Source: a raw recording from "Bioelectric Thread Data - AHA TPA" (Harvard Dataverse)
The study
The authors make fibrin threads seeded with human iPSC-derived cardiomyocytes (GCaMP6f line), meant to carry excitation between pieces of heart tissue. This collection tests delivering them as sutures into one isolated, perfused healthy rat heart, which received three sutures in turn; its trials are not independent samples.

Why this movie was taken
It is a dye test of the left ventricle, before suturing (inferred from the log), with voltage dye RH237 only, very dim. No stimuli are on the recorded trigger channel; use of a contraction blocker is not recorded. Left panels: raw fluorescence in grey. Right: change from a running resting baseline (0.4 s), black-purple-orange-pale yellow, lightly smoothed, damped in dim areas. Top: 580 nm emission, dF/F 0-2.9%, brightening inferred to be depolarisation; the vertical line is a sensor artefact. Bottom: 520 nm, dF/F 0-2.5%, probably only background fluorescence. Camera order is inferred and the cameras are not registered. 409 frames of 5 ms (averaged from 1 ms frames), 0-2.04 s, the whole recording; µm per pixel unknown. Motion is not corrected: flicker at edges and texture can be movement, and glow beside tissue scattered light.

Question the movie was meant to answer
With RH237 alone, does either camera show a fluorescence change over time, where and when, and can it be told apart from movement or noise?

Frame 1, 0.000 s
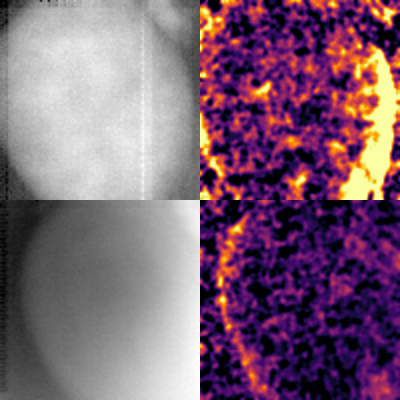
The left ventricle of an isolated rat heart is kept alive by oxygenated solution perfused retrogradely through its coronary arteries. With no recorded pacing, it should beat from its own pacemaker: the His-Purkinje network delivers excitation, sodium current depolarises each myocyte, and gap junctions pass the impulse to its neighbours within milliseconds. Calcium entry then triggers calcium release and, unless contraction is blocked, shortening. RH237 sits in the myocyte membranes and reports voltage. No calcium dye is present and the GCaMP6f sutures are not yet in place, so the 520 nm camera serves roughly as a control for movement and background.

At this first moment the ventricle is displaced from its average position, either by its own beat or by the whole heart swaying on its support. The 580 nm signal is saturated in a crescent along one curved margin, with weaker patches at the opposite margin, while the ventricular face shows only scattered speckle near the noise level. A thin rim also rises at the ventricle's edge at 520 nm, where little voltage signal is expected. Tissue sliding across a steep brightness boundary would explain both. The crescent's broader inner fringe could include depolarised myocardium, but one frame cannot separate the two. A test is whether the face itself brightens abruptly at 580 nm alone, independently of the edges.

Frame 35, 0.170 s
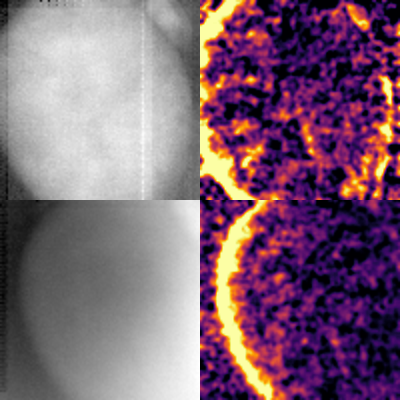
The ventricle sways from one side to the other as a whole. It turns near 0.06 s and is back at its mean position by about 0.155 s, and both of its margins shift in the same direction, which is what a swinging heart does; a contracting chamber should instead draw its margins together. The 580 nm crescent is widest at about 0.075 s, when the opposite rim at 520 nm has vanished. From about 0.115 to 0.170 s the crescent collapses to a broken line and the opposite margin flares at both wavelengths, as the raw outline moves that way. Background fluorescence follows the swing, so displacement explains the rims better than voltage does. The crescent's inner fringe fades with it, weakening the idea of depolarised myocardium there.

No sudden brightening crosses the ventricular face, so no impulse has yet activated this myocardium during the recording; rat ventricle normally activates within about 10-20 ms, far faster than this change. Several patches persist to about 0.085 s, then fade as the swing reverses, so they are probably moving tissue texture. Passive rocking on the support seems likelier than a beat, though a weak contraction could still be setting the heart in motion.

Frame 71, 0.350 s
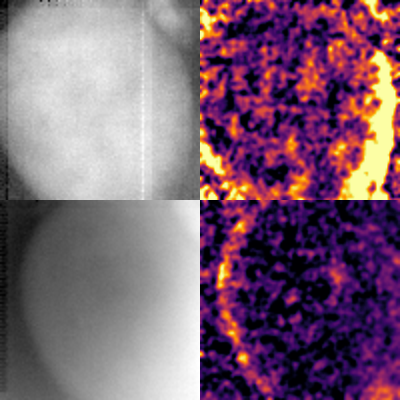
The ventricle fires an action potential just after this interval opens. At 0.175 s the lower and crescent-side parts of the face brighten at 580 nm; by 0.180 s nearly the whole face is up by about 1.6%, the last to rise being the part farthest from that start, and it is back near its resting level by about 0.195 s. The 520 nm face does not change, so movement and shared lamp flicker are poor explanations. This is what excitation should look like: sodium current depolarises the myocytes, gap junctions carry the impulse across the face within about 5-10 ms, and early potassium current repolarises them quickly. In isolated rat epicardial myocytes half of repolarisation takes about 10 ms [PMC2862027].

The heart meanwhile completes its sway, reaching the far end near 0.24 s and recrossing its mean position at about 0.335 s. The opposite rim is broadest at 0.20-0.26 s at both wavelengths, and the crescent is saturated again by 0.350 s, so one swing takes about 0.35 s. The impulse arrived when the heart was already well into this stroke and so did not start it.

At full excursion the myocardium behind the swing darkens at both wavelengths, and a streak, perhaps a surface vessel or fold, appears in both cameras; these follow position, not voltage.

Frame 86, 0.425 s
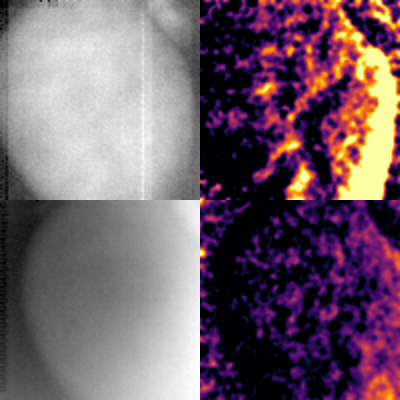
The ventricle is electrically at rest while the heart sways back to the displaced position it held near the start. The 580 nm crescent widens inward and up along its margin and nears its greatest extent, while the 520 nm rim on the opposite margin fades by about 0.375 s and falls below baseline by 0.410 s. This repeats the 0.000-0.085 s sequence about 0.35 s later, so the sway is regular.

No second whole-face rise follows the one at 0.180 s: the face only flickers by the amount it does from frame to frame, and the side away from the crescent is nearly dark by 0.400 s. The sway has therefore come round again without an impulse at the same phase, since the first action potential fell on the stroke away from the crescent. Electrical activation and displacement may not be coupled.

Patches and a streak beside a dark band then sharpen on the face and stay nearly in place for tens of milliseconds. A spreading impulse would not do this; shifted surface texture, perhaps vessels or folds, probably would.

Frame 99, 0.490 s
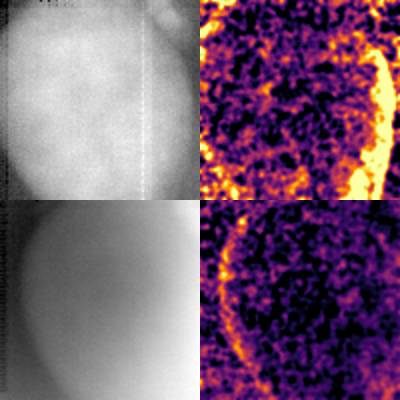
The ventricle fires its second action potential. At 0.450 s the centre, lower and crescent-side face brighten at 580 nm while the far side is still dark; by 0.455 s the far side has lit up too, and the whole face is about 1.7% above rest. The glow then weakens over about 15-20 ms and is gone by 0.475 s, with only a slight change at 520 nm. A front that crosses the face in roughly 5 ms is what sodium-current excitation relayed through gap junctions should give, and the quick decline fits the short rat action potential. Movement would not make one side lag the other like this at one wavelength only.

The first action potential peaked at 0.180 s, so the interval is about 0.275 s, or some 215-220 beats per minute, a plausible intrinsic rate for an isolated rat heart. One interval cannot establish rhythm.

The heart has just passed the crescent-side end of its sway and begins to return: the crescent narrows, and the opposite rim is faint at 0.480 s and continuous at 520 nm by 0.490 s. The previous impulse fell at mid-stroke, and the swing, at about 0.35 s, is slower than the electrical interval. The sway is therefore probably not the heartbeat.

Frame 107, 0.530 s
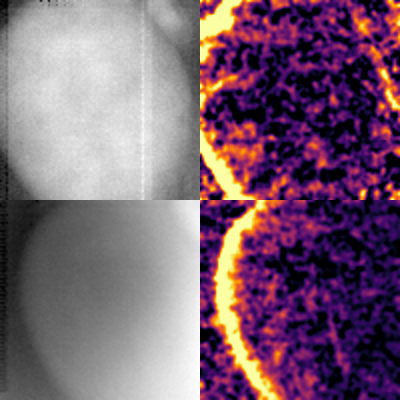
The heart sways back past its mean position, which it crosses near 0.505 s, carrying the ventricle's wall toward the opposite margin over about 40 ms. The 580 nm crescent thins steadily to a broken line by 0.530 s, while the opposite rim becomes a thick, saturated band at both wavelengths. The crescent reached a similar stage at 0.170 s, so the swing repeats every 0.35-0.36 s. This gradual, shared exchange between margins is displacement, unlike the abrupt 580 nm upstroke of the action potential.

The myocytes have repolarised and stay at rest: the ventricular face shows only single-frame flicker, such as weak rises at 0.495 and 0.525 s that are within the noise. An action potential lasting only some 20-30 ms leaves most of each electrical cycle quiet, so this is expected soon after the 0.455 s impulse. Patches near the advancing margin from 0.515 s are probably shifted tissue texture. The thin 520 nm streak also returns, as it did near full excursion in the first swing, so it is probably a surface vessel or fold moving with the wall.

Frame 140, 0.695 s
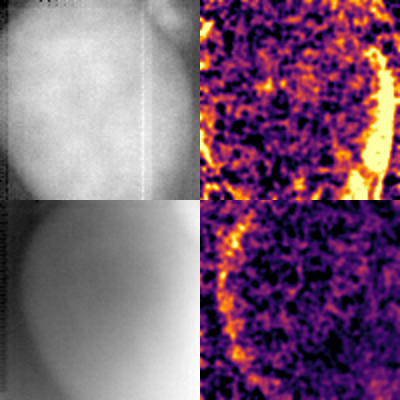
The ventricle rests electrically for this whole interval while the heart completes its second sway. The opposite rim is saturated at both wavelengths from about 0.560 to 0.610 s, with the far end of the swing near 0.59 s, then thins by 0.670 s and is a broken line at 520 nm by 0.695 s. The 580 nm crescent reappears as fragments at 0.670 s and is saturated by 0.695 s, close to its state at 0.350 s. The swing period therefore stays near 0.35 s. Any apparent dwell at the far end probably reflects the saturated display, because the raw outline moves smoothly throughout.

No whole-face 580 nm rise occurs; a slightly brighter face at 0.695 s lasts one frame and is no larger than ordinary flicker. The last impulse peaked at 0.455 s, so 0.24 s have passed without another, consistent with the interval of about 0.275 s between the first two. The face darkens and recovers slowly at both wavelengths as the wall moves out and back, which is displacement. The streak, visible at both wavelengths near full excursion and fading on return, is probably surface anatomy shifted with each swing.

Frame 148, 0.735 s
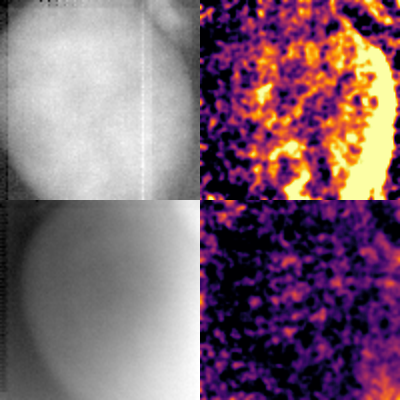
The ventricle begins its third action potential at the end of this interval. At 0.735 s the 580 nm signal jumps across the centre, the lower and the crescent-side face in one frame, while the far side is only starting to rise and the 520 nm face stays flat. This is the order seen at 0.450 s, when the crescent side also led the far side, and it comes 0.285 s later. Depolarisation spreading from the lower, crescent-side myocardium through gap junctions fits; tissue sliding would not be so sudden or so confined to the voltage band. A rhythm of about 0.28 s, or 210-215 per minute, is emerging, as expected of a pacemaker within the heart.

The heart meanwhile sways toward the crescent-side margin. The opposite 520 nm rim is still a thin line at 0.700 s and gone by 0.710 s, while the 580 nm crescent thickens inward over the following 25 ms. The same stage came about 0.35 s earlier, so displacement keeps its own, slower period. This impulse arrives before the turn of the swing, the previous one came just after it, and the first at mid-stroke. The patches beside a dark band, forming since about 0.710 s, are texture carried by the wall.

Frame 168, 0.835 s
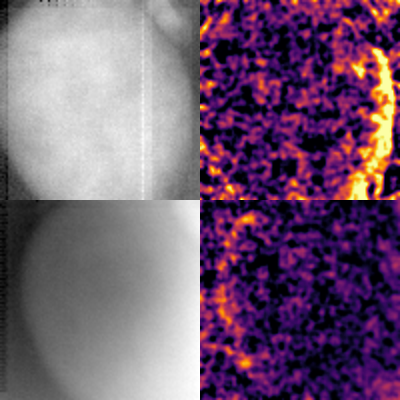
The ventricle completes its third action potential and repolarises. The far side of the face joins in at 0.740 s, where the 580 nm glow peaks at about 1.8%; much of it is lost by 0.745 s and the face is near rest by about 0.760 s. Rat ventricular myocytes repolarise early through transient outward potassium current, so a spike this brief is normal for the species. The peak comes 0.285 s after the last one at 0.455 s, making the rhythm regular so far. No further impulse follows in this interval.

The heart passes the crescent-side end of its sway near 0.765 s and begins to reverse. The 580 nm crescent stays broad until about 0.815 s and then thins, while the opposite 520 nm rim is a broken line by 0.835 s, about 0.35 s after the same stage of the previous swing. The patches and streak outlast the glow and stay nearly in place as they weaken and dissolve by 0.835 s when the wall slides back, so they are moving surface texture. Position thus changes slowly and for long, and voltage quickly and briefly, and the two can be told apart by their time course.

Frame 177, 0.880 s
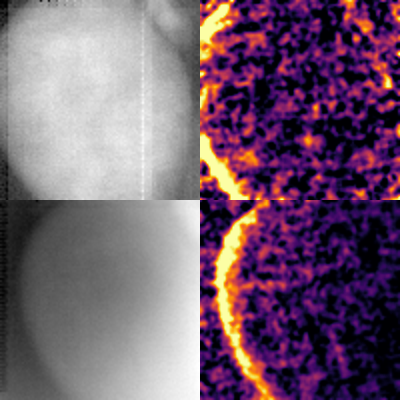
The heart makes its third return sway, crossing its mean position near 0.855 s and carrying the ventricle's wall toward the opposite margin over about 45 ms. The 580 nm crescent thins to a broken line by 0.860 s and a few fragments by 0.880 s, while the opposite rim thickens from a faint line to a saturated band at both wavelengths. This matches the stroke ending near 0.530 s, so the swing period stays near 0.35 s. The exchange between margins is gradual and shared with the control wavelength, as displacement predicts.

The ventricular myocytes are at rest between impulses. The face brightens weakly at 580 nm for a single frame at 0.865 s, which is noise, and no rise of action-potential size appears. The same return stroke began with an impulse in the second swing and had one midway in the first, but has none here, so the stroke does not need excitation to drive it. Small patches near the advancing margin and mid-face at 0.880 s may be shifted texture. The 520 nm face dims on the side the wall is leaving, which again points to movement.

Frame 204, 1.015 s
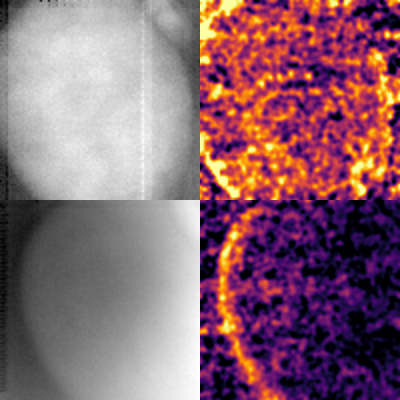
The ventricle fires its fourth action potential at 1.015 s. The face is still dim at 0.990 s and scarcely changed at 1.010 s, then bright almost throughout one frame later, while the 520 nm face barely changes and the crescent is only fragmentary. A regenerative impulse through coupled myocytes does this, and neither camera's rim explains a rise so widespread and wavelength-specific. It peaks 0.275 s after the one at 0.740 s, so four impulses now lie 0.275-0.285 s apart, about 215 per minute.

The heart has meanwhile swung to the far end, near 0.935 s, and is partway back. From 0.900 to 0.950 s the opposite rim is saturated at both wavelengths, with the familiar streak and darkened face of shifted anatomy, and it thins from 0.970 s. The rim is narrower than in the first two swings and the excursion is about a quarter smaller than in the second, so the sway is dying down. A driven beat of constant strength would not fade like this; a heart rocking freely on its support would.

This impulse arrives during the stroke toward the crescent, a phase not used before. The electrical rhythm is thus independent of the swing.

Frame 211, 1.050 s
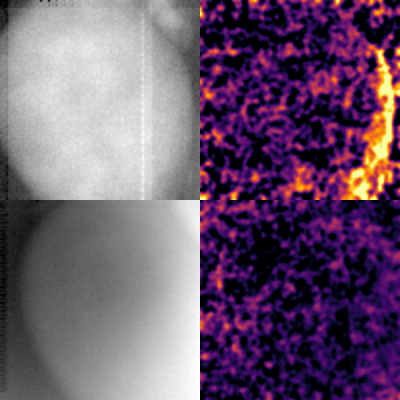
The ventricle repolarises after its fourth action potential. The 580 nm glow is still strong at 1.020 s, patchier at 1.025-1.035 s and gone by 1.040 s, with little matching change at 520 nm. The crescent-side face fades first, whereas the side toward the opposite rim stays bright for another 5-15 ms. A fall within 15-25 ms is normal for rat ventricle, where transient outward potassium current repolarises myocytes early. The lag of the far side fits its later activation, though regional differences in action potential duration, or the wall's own movement near that rim, could add to it.

The heart continues its sway toward the crescent-side margin, crossing its mean position near 1.03 s. The opposite rim fades at both wavelengths, is down to fragments by 1.040 s and is essentially gone by 1.045 s, while the 580 nm crescent grows from scattered patches to a continuous, saturated band. The swing keeps its period near 0.35 s. Its smooth course is not visibly altered by the impulse, so any contraction that follows this excitation is too weak to see here, perhaps because contraction is blocked.

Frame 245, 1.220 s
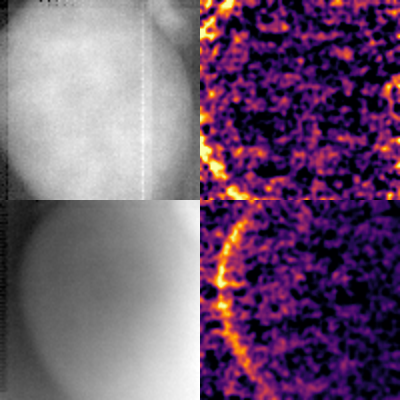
The ventricle stays electrically at rest while the heart completes its fourth crescent-side sway and is well into the return. The 580 nm crescent is broadest from about 1.075 to 1.135 s, thins by 1.165 s, breaks up by 1.190 s and is nearly gone by 1.220 s. The opposite 520 nm rim is faint at 1.190 s and continuous by 1.220 s, with a 580 nm rim at that margin too. The turn comes near 1.10 s and the mean position is recrossed near 1.195 s, so the period holds at about 0.35 s, but the excursion is now only about half that of the first swing and the crescent's saturated area is less than half. The sway is losing energy, as a freely rocking heart should.

No whole-face 580 nm rise occurs. A slightly brighter face at 1.135 s lasts one frame and is within the noise. Since the last impulse peaked at 1.015 s, 0.205 s have passed, still short of the usual 0.28 s, so silence is expected. One small patch on the lower face stays nearly fixed until 1.165 s, then vanishes as the wall returns, so it is probably surface texture.

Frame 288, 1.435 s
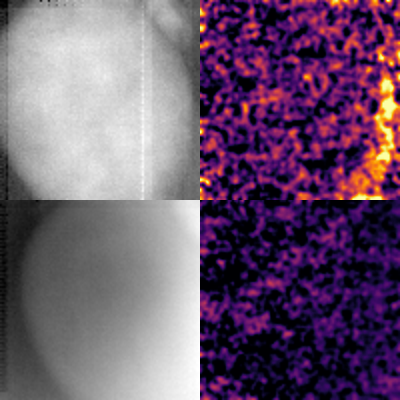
The ventricle fires its fifth action potential. At 1.295 s the lower and crescent-side face begins to brighten at 580 nm while the rest is still at rest; by 1.300 s the whole face is up by about 1.8%, strongest toward the opposite rim, and the 520 nm face does not follow. The glow halves within about 10 ms and is gone by 1.330 s. The peak comes 0.285 s after that at 1.015 s. Five impulses at nearly equal intervals, each starting in the same part of the face, are hard to explain by detector or lamp noise and are what a regular intrinsic pacemaker should produce through the conduction system and gap junctions.

The heart is at the opposite end of its sway, near 1.285 s, when this impulse arrives, so yet another swing phase coincides with excitation. The opposite rim peaks at 1.255-1.300 s, is weaker than in earlier swings, breaks up by 1.365 s and is gone by 1.400 s. The 580 nm crescent then reappears as patches and is nearly continuous by 1.435 s. The heart recrosses its mean position near 1.395 s, later than a strict 0.35 s would give, so the dying sway is becoming less regular.

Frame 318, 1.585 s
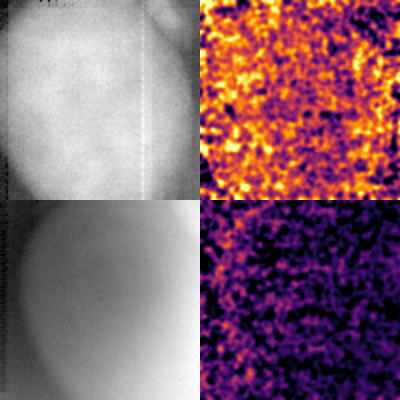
The ventricle fires its sixth action potential as this interval closes. At 1.580 s the lower and crescent-side face is already brighter at 580 nm; by 1.585 s nearly the whole face is bright, at about 2%, strongest on the side away from the former crescent. The 520 nm face does not follow. The peak falls 0.285 s after the fifth, so the rhythm holds, and the front again enters from the lower, crescent side and crosses the face in about 5 ms. Sodium-current excitation spreading through gap junctions accounts for the speed, the order and the wavelength.

The face was electrically quiet before that. The heart passes the crescent-side end of its sway near 1.48 s, with an excursion only about a quarter of the first: the crescent is narrow and only partly saturated, weakens after about 1.510 s and is in fragments by 1.560 s. At 1.585 s the heart is just past its mean position, and only a faint, diffuse 520 nm rim returns at the opposite margin. With so little movement left, the glow stands out as clearly as it did during the large early swings, which shows that its size does not depend on displacement.

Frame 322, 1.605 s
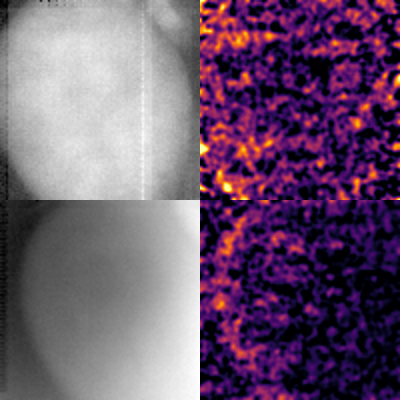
The ventricle repolarises after its sixth action potential. About half of the 580 nm signal is gone within 5 ms, first over the centre and crescent side; it falls further by 1.595 s and is near rest by 1.605 s. The side activated last, toward the opposite margin, stays bright longest. Early potassium current repolarises rat epicardial myocytes by half in about 10 ms [PMC2862027], and the face activates within roughly 5-10 ms, so even the summed signal should be a narrow spike. The brevity therefore does not count against voltage. The whole-face time course, with a 5-10 ms rise and a 20-30 ms decline, is like that of the earlier impulses.

The heart is swaying slowly toward the opposite margin, where the 520 nm rim gradually strengthens into a broken line, so displacement may add to the lingering 580 nm signal there. This rim comes about 0.39 s after a similar stage near 1.190-1.220 s. The late, small swings are slower than the first, while the electrical interval has not changed, further separating the two.

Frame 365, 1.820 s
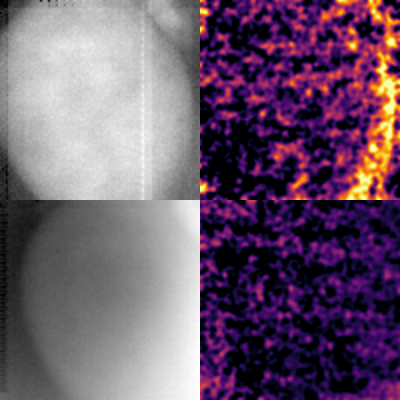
The ventricle is electrically at rest between impulses while the heart makes another small sway. The opposite rim is brightest, though only partly saturated, at 1.675-1.710 s, thins by 1.750 s and is almost gone by 1.785 s at 520 nm, while the 580 nm crescent forms and is continuous, if narrow, by 1.820 s. The far end of the swing comes near 1.68 s and the mean position is recrossed near 1.775 s. That end was previously reached near 1.285 s, so this swing took about 0.39 s, against 0.35 s at first, and its excursion is about a third of the original. A self-excited beat would not slow and shrink this way while its electrical interval stayed constant; a settling, passively rocking heart could.

The face gives no rise of action-potential size. It darkens during the outward stroke at both wavelengths and recovers modestly at both by 1.750-1.785 s, as moving tissue would. The last impulse peaked at 1.585 s, and the 0.235 s since then are shorter than the usual 0.28 s, so the ventricle is not yet due to fire. At 1.820 s the 580 nm face is patchy, with the far lower part dark, as at this phase of earlier swings.

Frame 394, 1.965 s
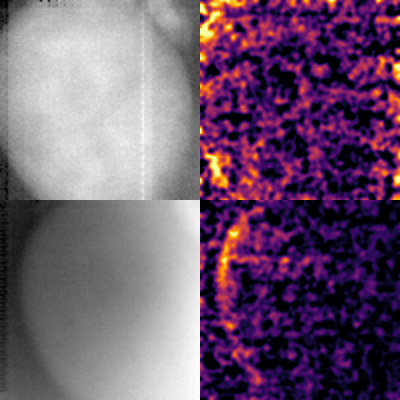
The ventricle fires its seventh action potential. At 1.865 s the lower, central and crescent-side face lights up at 580 nm after being dark one frame earlier; the upper part and the side toward the opposite rim reach their maximum only at 1.870 s. The signal fades over 15-20 ms and is near rest by 1.885 s, while 520 nm barely responds. The peak follows the sixth by 0.280 s. All seven impulses, at 0.180, 0.455, 0.740, 1.015, 1.300, 1.585 and 1.865 s, are 0.275-0.285 s apart, about 214 per minute. This is a regular ventricular rhythm, presumably from the heart's own pacemaker, with excitation entering the face from the same region.

The heart is at the crescent-side end of its sway when this impulse arrives, near 1.855 s, and then reverses: the crescent thins by 1.915 s and fragments by 1.940 s, while the opposite 520 nm rim emerges and is almost continuous by 1.965 s. The excursion is slightly larger than in the previous swing but still about a third of the first. The seven impulses have fallen at seven different points of the swing, so contraction triggered by each one cannot be what sets its period. Weak pushes from the beat may still help keep the heart rocking.

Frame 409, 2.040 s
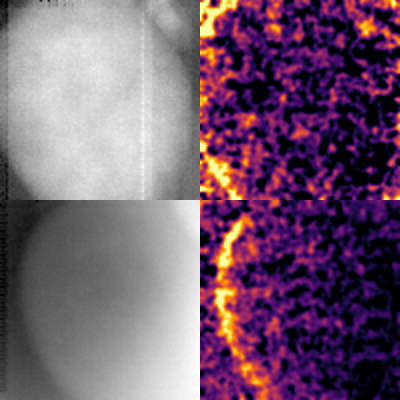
The ventricle stays electrically at rest as the heart makes its sixth sway toward the opposite margin, where it still is when the recording ends. The opposite rim fills in by 1.980 s and becomes a continuous, partly saturated band at 520 nm by 2.030 s, with a patchier 580 nm rim, while the myocardium on the side being left darkens in both cameras, as displacement predicts. The outline is still creeping outward in the last frames, so this swing has not yet turned.

The 580 nm face flickers weakly at 2.000-2.015 s, within its usual noise, and no impulse occurs. With the last one at 1.865 s and an interval near 0.28 s, the next would be due after the recording.

Over the whole record, the two cameras show two separate processes. Sway of the heart moves bright edges at both wavelengths, slowly and with fading strength. Action potentials brighten the RH237-stained face at 580 nm alone, abruptly and regularly. The impulse should lead on to calcium release and shortening, yet no movement at its rhythm stands out, so contraction here is probably blocked or too weak to see.

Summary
The isolated left ventricle is fed through its coronary arteries and excites itself regularly. Sodium current depolarises each myocyte, gap junctions pass the impulse on, and early potassium currents repolarise it. RH237 shows this directly: the face brightens at 580 nm in seven brief action potentials, peaking at 0.180, 0.455, 0.740, 1.015, 1.300, 1.585 and 1.865 s, 0.275-0.285 s apart (about 214 per minute). Each rises by 1.6-2.0% within 5-10 ms and fades over 20-30 ms.

Separately, the whole heart sways from side to side. A 580 nm crescent marks one end, near 0.06, 0.42, 0.76, 1.10, 1.48 and 1.86 s; a rim at both wavelengths marks the other, near 0.24, 0.59, 0.94, 1.29 and 1.68 s, with a further end still being approached at 2.04 s. The swing takes 0.34-0.39 s and shrinks to about a third of its first size. It keeps no fixed relation to the impulses.

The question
Yes. The 580 nm camera records a real voltage signal over the ventricular face at the seven times above; the 520 nm face shows no matching rise. It stands about 8-11 times above frame-to-frame noise. It starts on the lower, crescent-side face (for example at 0.450 s, with the far side following at 0.455 s) and crosses the face in about 5-10 ms, near the limit of 5 ms frames. Regular timing, a consistent starting region, the rat-like time course and the absence of a 520 nm response tell it apart from noise and shared lamp flicker. A repeat recording of this heart with RH237 alone gives seven similar glows about 0.278 s apart, and one with di-4-ANEPPS added gives unmistakable action potentials 0.276 s apart with a similar spread.

Movement dominates the margins at both wavelengths. It is told apart by being slow, following edges, appearing in both cameras, having a different period and fading with time. The signal is weak, so single beats show only a coarse activation order.

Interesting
The swing is not the heartbeat: impulses fall at every phase of it, both margins move the same way, and it dies down while the electrical rhythm stays constant. It is probably passive rocking of the suspended heart, though pump pulses or weak contraction could help sustain it; mechanical resonance near 3-4 Hz is described in contracting rabbit hearts [PMC7264405]. In the di-4-ANEPPS recording the sway nearly stops while action potentials continue. Stilling the heart against a support would test this.

No movement at the impulse's rhythm was found, so contraction is probably blocked or very weak; motion too small for this image cannot be excluded. Ventricular pressure with a simultaneous ECG would decide. The rate is slower than the roughly 310 per minute reported for untreated isolated rat hearts [PMC3953749], perhaps because of temperature, preparation or a drug.

Activation repeatedly starts in one part of the face, perhaps where Purkinje-delivered excitation reaches the surface. I have moderate confidence in the order and little in the cause; the unaveraged 1 ms frames, averaged over the seven beats, would map it. The far side also fades last, which may be later activation, a longer action potential there, or residual motion.

